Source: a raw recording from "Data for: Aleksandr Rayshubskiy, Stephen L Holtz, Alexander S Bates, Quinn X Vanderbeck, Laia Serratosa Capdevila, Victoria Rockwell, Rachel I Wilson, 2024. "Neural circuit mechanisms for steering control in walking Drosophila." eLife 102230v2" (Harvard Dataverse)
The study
The authors study the neural circuits that control steering in walking Drosophila. This part of the deposit is two-photon imaging of the central complex in living flies, inferred to be tethered on a ball: 177 trials from four experimental and four control flies.

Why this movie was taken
It is one of many control trials. From its label, E-PG compass neurons (60D05) carry GCaMP6f, and a P2X2 (ATP-gated channel) transgene is present without the P-EN1 driver; in experimental flies, puffs are meant to activate P-EN1. Top: green is inferred GCaMP6f, magenta the red detector (source unknown). Bottom: green dF/F of the same field, black-red-yellow-white for 0 to 1.5; baseline is each pixel's 20th percentile. Inferred puffs (presumably ATP; dose and site unrecorded) at 1.2, 12.9, 19.8, 28.2, 35.0, 42.8, 49.0 and 56.2 s. 250 frames, 0.2421 s apart, 0 to 60.5 s; each averages 3 volumes of 16 planes, so depths overlap. Smoothed, no motion correction: brain movement can change dF/F. Neuropil, orientation and scale are not given; walking is not shown.

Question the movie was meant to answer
Without the P-EN1 driver, does the green signal change over the trial, where, and does any change bear a consistent relation to the puff times?

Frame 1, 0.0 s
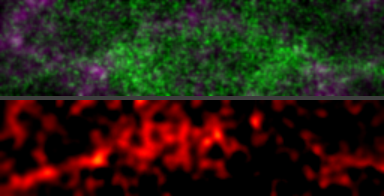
E-PG neurons are the fly's compass cells. From other work, each takes input in a wedge of the ellipsoid body and sends its axon to the protocerebral bridge and gall, and the population holds one bump of activity in the ring, repeated across the bridge, that tracks heading. P-EN1 neurons receive bridge input together with turning signals and project back to the ring offset by a wedge, pushing the bump round as the fly turns (PMC5440168). GCaMP6f reports E-PG calcium, a slow proxy for firing. In experimental flies, ATP would open P2X2 channels, depolarise P-EN1 and displace the bump; here, without the driver, P-EN1 should lack the channel, so puff-locked changes would point to leaky expression, native ATP sensitivity, mechanical disturbance or behaviour.

Before the first puff, the E-PG population already shows uneven GCaMP6f signal. Raw GCaMP6f fills a broad arch of neuropil with two stronger flanks, which partly reflects how much indicator and process lies there. Relative to baseline, the signal is moderately raised through one half and the middle, extending along a lateral strand on that same side, while much of the other half is near baseline apart from a weaker outer patch. This could be heading-related activity, but the rise follows a strand outside the neuropil, as a displaced brain would also produce. A single noisy frame with overlapping depths cannot identify a bump, or decide between bridge and ellipsoid body.

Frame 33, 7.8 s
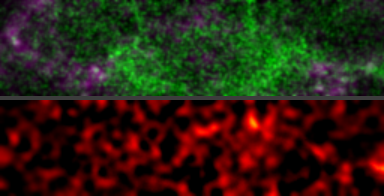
E-PG calcium rises briefly and locally around the inferred first puff, but the rise starts before it. GCaMP6f dF/F is already up in one patch at the field's lower edge by 0.7 s, passes half its peak at 1.0 s and is near the top of its scale from 1.2 to 1.7 s, on the side that was quiet at the start, just off the midline. The raw signal brightens there too. Little remains by 2.7 s, and the neuropil is near baseline at 3.9 and 5.1 s. A weaker rise then begins in the same place at 5.8 s and crosses the midline, standing in the opposite half at 6.3 s, far from any listed puff, and is gone by 7.8 s.

The first rise therefore cannot be a response to the puff, and the second needs none. A compass bump moving along E-PG neurons fits both, especially the crossing, although the field cuts off the lower part of the neuropil. The thin lateral strand beside the first patch stays bright at 2.7 s while the brain is displaced away from the lower edge, so movement is a likely source of that streak. The opening half-sided pattern had gone within one 0.24 s frame, faster than GCaMP6f decay would allow, so it was probably not a heading bump.

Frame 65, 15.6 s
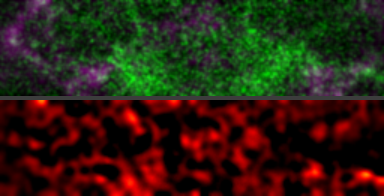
E-PG calcium surges strongly but briefly after the inferred second puff. The neuropil is near baseline at 12.9 s. GCaMP6f dF/F starts to climb at about 13.8 s and by 14.3 s saturates in one patch at the field's lower edge, just off the midline toward the lateral strand, with raw fluorescence brightening too. The surge is gone by 15.6 s, a decay fast enough for GCaMP6f after a short burst of firing.

Only a small part of the E-PG population participates, which fits a shifting compass bump better than ATP exciting every E-PG neuron. A puff could still move the bump indirectly, by startling the fly or making it turn. Narrow bright contours run along the flank and strand at 14.3 s, yet the brain lies close to its average position, so they probably report active E-PG processes more than movement.

This patch occupies the same sector as the first one at 1.2 s. A moderate rise also filled that sector from 9.7 to 10.2 s, far from any puff, after a faint one in the opposite half at 9.0 s. Rises have so far come to this sector about every 4 s (1.5, 5.8, 10.0 and 14.3 s), so the coincidence with the second puff may be chance.

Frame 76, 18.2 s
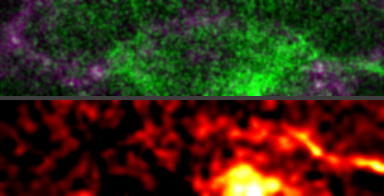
E-PG calcium surges again without a nearby puff: this rise comes about 5 s after the second inferred puff and 1.6 s before the next. The neuropil stays near baseline through 16.5 s, and only weak activity gathers along the lower edge from 17.0 to 17.7 s. By 18.2 s GCaMP6f dF/F saturates there, off the midline toward the lateral strand, with raw fluorescence brightening too. That side of the arch also rises moderately, while the opposite half stays low.

The patch lies in the sector active at 1.2 and 14.3 s, a little farther toward the strand, and follows the 14.3 s peak by about 4 s, which weakens the case that the puff caused that surge. A rise on one side that starts near the midline fits a bump arriving in E-PG neurons of one sector, perhaps as the fly turns, though walking is not shown. The brain did shift away from the lower edge between 17.3 and 18.0 s, which may have sharpened the onset. It was displaced farther the same way at 3.4 s with no patch, however, so the surge is mainly E-PG calcium.

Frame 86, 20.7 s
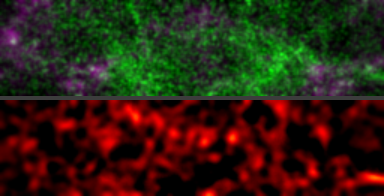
E-PG activity leaves the lower edge and climbs the arch around the third inferred puff, which brings no comparable new rise in its first 0.9 s. The patch at the lower edge stays strong at 18.7 s, weakens by 19.0 s and is near baseline by 19.4 s, so the surge there lasted little more than a second and both began and ended without a puff. As it fades, GCaMP6f dF/F rises moderately higher in the arch on the same side, from 19.0 to about 20.0 s. This begins before the puff at 19.8 s and is fading after it, so the puff need not explain it. A later response remains possible, since the second surge lagged its puff by more than this.

From other work, E-PG neurons usually hold a bump somewhere, and here the activity probably passed to neighbouring neurons higher on the strand side, as it would if the fly kept turning. The upper focus is still present at 19.2 s, when the brain has shifted back toward the lower edge, so displacement alone is a poor explanation. The flank contour and strand outlast the patch at 19.0 s, and both return faintly by 20.2 s, when the brain is displaced, so movement contributes to those thin lines.

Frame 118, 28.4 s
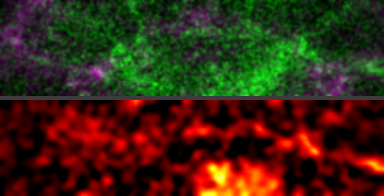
The E-PG population surges twice more near the lower midline, and both surges begin without a puff. The lower edge on the strand side stays near baseline from 21.9 to 23.3 s, giving no sign of a delayed response to the third puff there, although a weak patch appears in the opposite half at 22.4 s. GCaMP6f dF/F then climbs from 23.6 s, at first around the midline, and saturates just off it by 24.5 s, 4.7 s after that puff; it is weak by 25.8 s. It builds again from 26.2 s, saturates at 27.2 s, a second before the fourth puff, and peaks about 27.9 s after shifting farther toward the strand. At 28.4 s, just after that puff, the patch persists but is weaker, so the puff did not start this activity.

A weak rise in the opposite half, then the midline, then the strand side is the order expected if a compass bump is carried across neighbouring E-PG neurons as the fly turns. Brain movement explains this poorly: the brain lies in almost the same place at 20.7 s, when the sector is quiet, as at 24.5 and 28.4 s, when it is active. The flank and strand are also weak when the patch saturates at 27.2 s.

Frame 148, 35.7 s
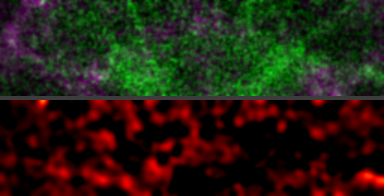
The E-PG population surges again in its recurring small sector, midway between puffs. The surge under way at the fourth puff is gone by 29.6 s; since earlier ones also ended within a second or two without a puff, this need not be suppression. The sector stays near baseline at 30.9 s, then GCaMP6f dF/F saturates at 32.1 s, 3.9 s after that puff and 2.9 s before the next, with raw fluorescence brightening too. The patch stays strong while moving from near the midline toward the strand by 32.8 s, is weaker and reaches further laterally at 33.3 s, and has ended by 34.5 s. No new surge is present at 35.7 s, 0.7 s after the fifth puff.

The shift toward the strand fits a bump passing to neighbouring E-PG neurons as the fly turns, in the same direction as before the fourth puff. Brain movement does not mimic it: between 32.1 and 32.3 s the brain moves back toward the lower edge, yet the patch persists. The flank contour accompanies the patch at 28.4, 32.1 and 33.3 s and is lost with it, so it probably marks active E-PG processes on that side. The strand persists faintly without the patch at 30.9 and 35.7 s, so it does not follow calcium alone.

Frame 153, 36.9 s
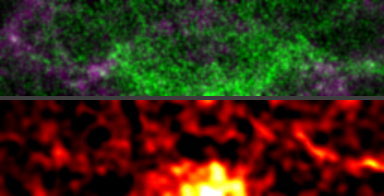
E-PG calcium surges again at the lower edge, about 1.7 s after the fifth puff. GCaMP6f dF/F there is near baseline through 36.2 s and barely raised at 36.4 s, rises at 36.7 s and saturates by 36.9 s, with raw fluorescence brightening too. The peak lies near the midline, with a weaker shoulder in the half opposite the strand. The surge at 14.3 s had a similar lag, but surges also begin without puffs, the first began before its puff, and the third puff was followed by no prompt surge, so the relation remains inconsistent.

The brain does shift slightly away from the lower edge between 36.2 and 36.9 s, so a little brighter neuropil may enter from below. The shift is small, however, and the brain was displaced farther the same way at 3.4 and 20.2 s without any patch forming there. The surge therefore mainly reports E-PG calcium. A start near the midline matches the surges at 24.1 and 32.1 s, as if a bump again enters this sector from the midline.

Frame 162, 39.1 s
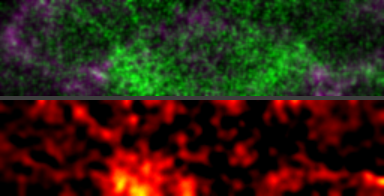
E-PG activity now moves through the population instead of simply ending in place. The GCaMP6f dF/F patch, near the midline at 36.9 s, shifts toward the strand while saturating at 37.4 to 37.9 s, then weakens by 38.4 s. By 38.9 s it is gone, replaced by a broad, weak rise across the midline, and by 39.1 s stronger activity has gathered in the opposite half, where raw fluorescence also brightens. This is a clear sign of a travelling compass bump. The last step could be a quick turn back across the midline, or a bump completing the ring by a route too dim or too deep to follow, because the crossing itself is not resolved.

Movement explains this poorly: the flank contour nearly vanishes at 37.4 s while the patch saturates, and the red-detector landmarks shift far less than the activity. Contour and strand are bright again at 37.9 and 38.4 s, on the active side only, so E-PG processes there probably share the rise. The opposite half becomes active about 4 s after the fifth puff; its earlier rises at 6.3 and 22.4 s had other lags, so its activity has no fixed relation to the puffs.

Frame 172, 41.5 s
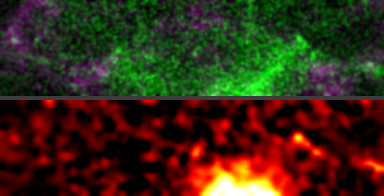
E-PG activity leaves the opposite half, and about a second later a much stronger surge builds back on the strand side. The opposite-half patch persists through 39.8 s, spreading higher into the arch at 39.6 s, then breaks up by 40.3 s. Only weak activity lies along the lower edge near the midline at 40.8 s. A GCaMP6f dF/F patch forms there by 41.1 s, then widens and saturates by 41.5 s with its centre farther toward the strand, and raw fluorescence brightens too.

This growth from the midline toward the strand resembles the shift after 36.9 s and fits a compass bump returning as the fly turns. The return crossing is not resolved, so the bump may have passed below the field or weakened and reformed. The surge starts over a second before the sixth puff, again without one nearby. Contour and strand are bright at 40.3 s without a patch, and red-detector landmarks shift little by 41.5 s, so lateral brain movement alone explains it poorly; depth shifts remain possible.

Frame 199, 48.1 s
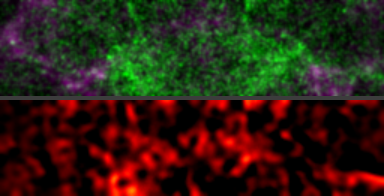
E-PG calcium surges once more in the recurring strand-side sector, about 3 s after the sixth puff, and then climbs the arch. The surge at 41.5 s has ended by 42.8 s, leaving only weak activity along the lower edge, and the sector is still quiet at 43.7 and 44.7 s. GCaMP6f dF/F rises from 45.4 s and saturates at 45.9 s, with raw fluorescence brightening too, and the lower-edge patch has faded by 47.1 s. This lag again differs from earlier ones, so no consistent relation to the puffs emerges.

As the patch fades, moderate activity stands higher in the arch on the same side from about 46.5 to 47.9 s, as it did after the 18.2 s surge. The opposite half rises weakly at the lower edge at 44.7 s, before the surge, and again at 48.1 s, after it. This order fits a bump carried up the strand side and round to the opposite half as the fly turns, although the opposite-half rises are faint and no crossing is resolved.

The brain is displaced away from the lower edge from 46.9 to 47.6 s, which probably lengthens the flank contour, yet no patch enters from below. The upper focus remains at 47.9 s, after the brain has moved back, so displacement alone does not explain it.

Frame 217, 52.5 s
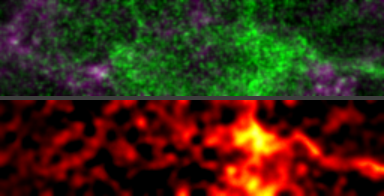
E-PG activity sweeps across the population after the inferred seventh puff, and this time the movement is resolved. Calcium is only weakly raised at 48.8 s. By 49.6 s GCaMP6f dF/F is strong along the lower edge around the midline, and at 50.3 s it broadens there, reaching into the opposite half. Activity then concentrates on the strand side at 51.0 s and becomes compact in the recurring sector by 51.8 s. By 52.5 s it extends high into the arch, where raw fluorescence also brightens.

This sequence fits a compass bump passed between neighbouring E-PG neurons, probably as the fly turns. The rise follows the puff by at most 0.6 s, so a startle is possible, but earlier puffs brought no such consistent response.

The strand moves away from the lower edge by 52.5 s, so the brain probably shifted. Activity climbs several times farther than the strand moves, however, making in-plane movement alone a poor explanation; a depth shift remains possible.

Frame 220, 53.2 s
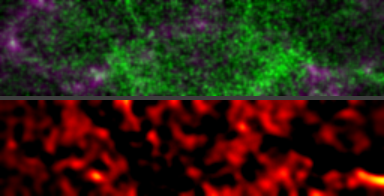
E-PG activity withdraws from the lower edge first, holds briefly high in the arch, then collapses about 4 s after the seventh puff and 3 s before the eighth. GCaMP6f dF/F at the lower edge on the strand side fades by 52.7 s while the upper patch persists, though weaker. By 53.0 s that patch is compact and strong again, and by 53.2 s the sector is near baseline. A bump moving up the arch could leave the lower edge first, but its final disappearance shows no onward path, so activity probably weakened or left the imaged depth.

At 53.0 s the patch is strong while the flank contour and strand are faint, so it probably reports mainly E-PG calcium. Its loss within one 0.24 s frame, however, is fast for GCaMP6f decay alone. The strand reappears brightly, closer to the lower edge, at 53.2 s, so a brain shift probably hastened the drop.

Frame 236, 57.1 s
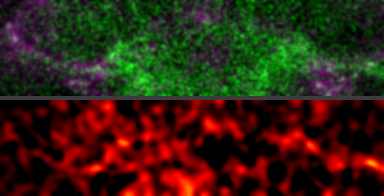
The E-PG population stays quiet for about two seconds, then a moderate rise forms just before the inferred eighth puff and shifts across the midline after it. Calcium is near baseline from 53.9 to 55.2 s. At 55.9 s GCaMP6f dF/F already hints at activity along the lower edge, near the midline on the strand side, and at 56.1 s, in the last frame before the puff, the patch is at its strongest. At 56.4 s, 0.2 s after the puff, it is still there but no brighter, and raw fluorescence is only slightly raised. By 57.1 s it has faded, leaving activity just over the midline toward the opposite half.

This sideways shift fits a compass bump passing between neighbouring E-PG neurons as the fly turns, this time away from the strand. It runs against the sweep after 49.6 s, so the fly probably turned back. The puff neither started nor strengthened the rise, though it could have altered its later course. The strand and red-detector landmarks move away from the lower edge by 57.1 s, so brighter neuropil may enter from below, though that alone would not carry activity sideways.

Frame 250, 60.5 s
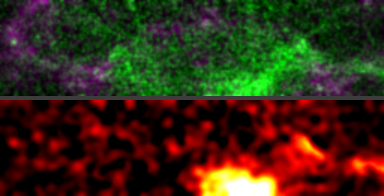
E-PG activity first fades in the opposite half, then surges in the recurring strand-side sector just before the trial ends. Weak calcium lingers along the lower edge of the opposite half at 57.6 s, and the neuropil is mostly near baseline by 58.8 to 59.3 s. GCaMP6f dF/F rises from 59.8 s and saturates by 60.0 s, 3.8 s after the eighth puff, and the patch holds its place at 60.5 s, with raw fluorescence clearly brighter. The surge comes about 4 s after the previous rise in this sector, as a compass bump returning on the fly's own rhythm would, though no crossing is seen.

The flank contour and strand brighten too, and the strand moves away from the lower edge, so the brain probably shifted. Yet the strand lay about as far away at 57.1 s without this patch, so in-plane movement alone cannot explain it.

Over the trial, this sector rose 14 times, every 3.6 to 5.8 s (mean about 4.5 s), and the puffs fell at all stages of that cycle, from 0.3 to 4.6 s before the next peak. Without the P-EN1 driver, I see no consistent puff response, though one trial cannot exclude a weak or occasional effect.

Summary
E-PG neurons are the fly's compass cells. From other work, they hold a bump of activity that tracks heading, and P-EN1 neurons shift it during turns. In this control fly, GCaMP6f reported E-PG calcium that was mostly near baseline, broken by brief surges in one sector at the lower edge, near the midline on the side of the lateral strand. This sector rose 14 times, every 3.6 to 5.8 s (about 4.5 s on average), beginning with the rise around 1.2 s and ending with the one at 60.0 s.

Activity also travelled. Within several surges it started near the midline and moved toward the strand (24 to 28 s, 32, 36.9 to 37.9 s). It then climbed the strand side of the arch after the surges at 18.2, 45.9 and 51 s, and weaker rises appeared in the opposite half between surges. From 49.6 to 52.5 s the sweep was resolved from midline to strand side to upper arch. At 5.8 to 6.3 s and 56.1 to 57.1 s it crossed the other way. This fits a compass bump moving as the fly turned, probably, since walking is not shown. In-plane brain movement was small and explains almost none of the surges.

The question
Yes, the green signal changes without the P-EN1 driver, mainly along the lower edge on the strand side, but with no consistent relation to the puffs. The rise at the first puff began about 0.5 s before it, the rise at the eighth was strongest just before it, and strong surges at 18.2, 27.2 and 41.5 s also started before a puff. Others came 0.6 to 4.7 s after one. The puffs fell at all stages of the cycle and did not visibly reset it. Averaged over the eight puffs, the active sector changed no more than at randomly shifted times. In one trial from each of two flies with P2X2 in P-EN1, the same measure found a large rise after the puffs.

The movie therefore argues against a large, reliable puff response in this control trial. A weak or occasional one is not excluded: another trial of this fly (trial 10) shows several surges soon after puffs, so the control needs averaging over trials.

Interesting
1. The surges are rhythmic, with a cycle of about 4.4 s that is still visible two cycles later, and rhythmic surges recur at about 5 and 7 s in two other trials of this fly. I am confident of the rhythm here. If each cycle were one circuit of the ring, the fly would be turning at about 80 degrees per second. Ball rotation would test this.

2. The lower midline leads the strand-side sector, and the flank and upper arch follow it by up to about a second, while the opposite half is active about half a cycle away. That order suggests one bump going round the ellipsoid body seen obliquely, rather than the repeated bumps of the bridge. Confidence is moderate, because the return through the opposite half is faint and some crossings reverse. Unaveraged volumes, separated by depth, would settle it.

3. The flank contour and strand brighten with the surges on that side, while the matching flank on the other side does not and the red-detector landmarks stay steady. They probably include active E-PG processes, although movement accounts for part of the strand's changes. A calcium-insensitive marker in the same cells, together with walking records, would separate the two.

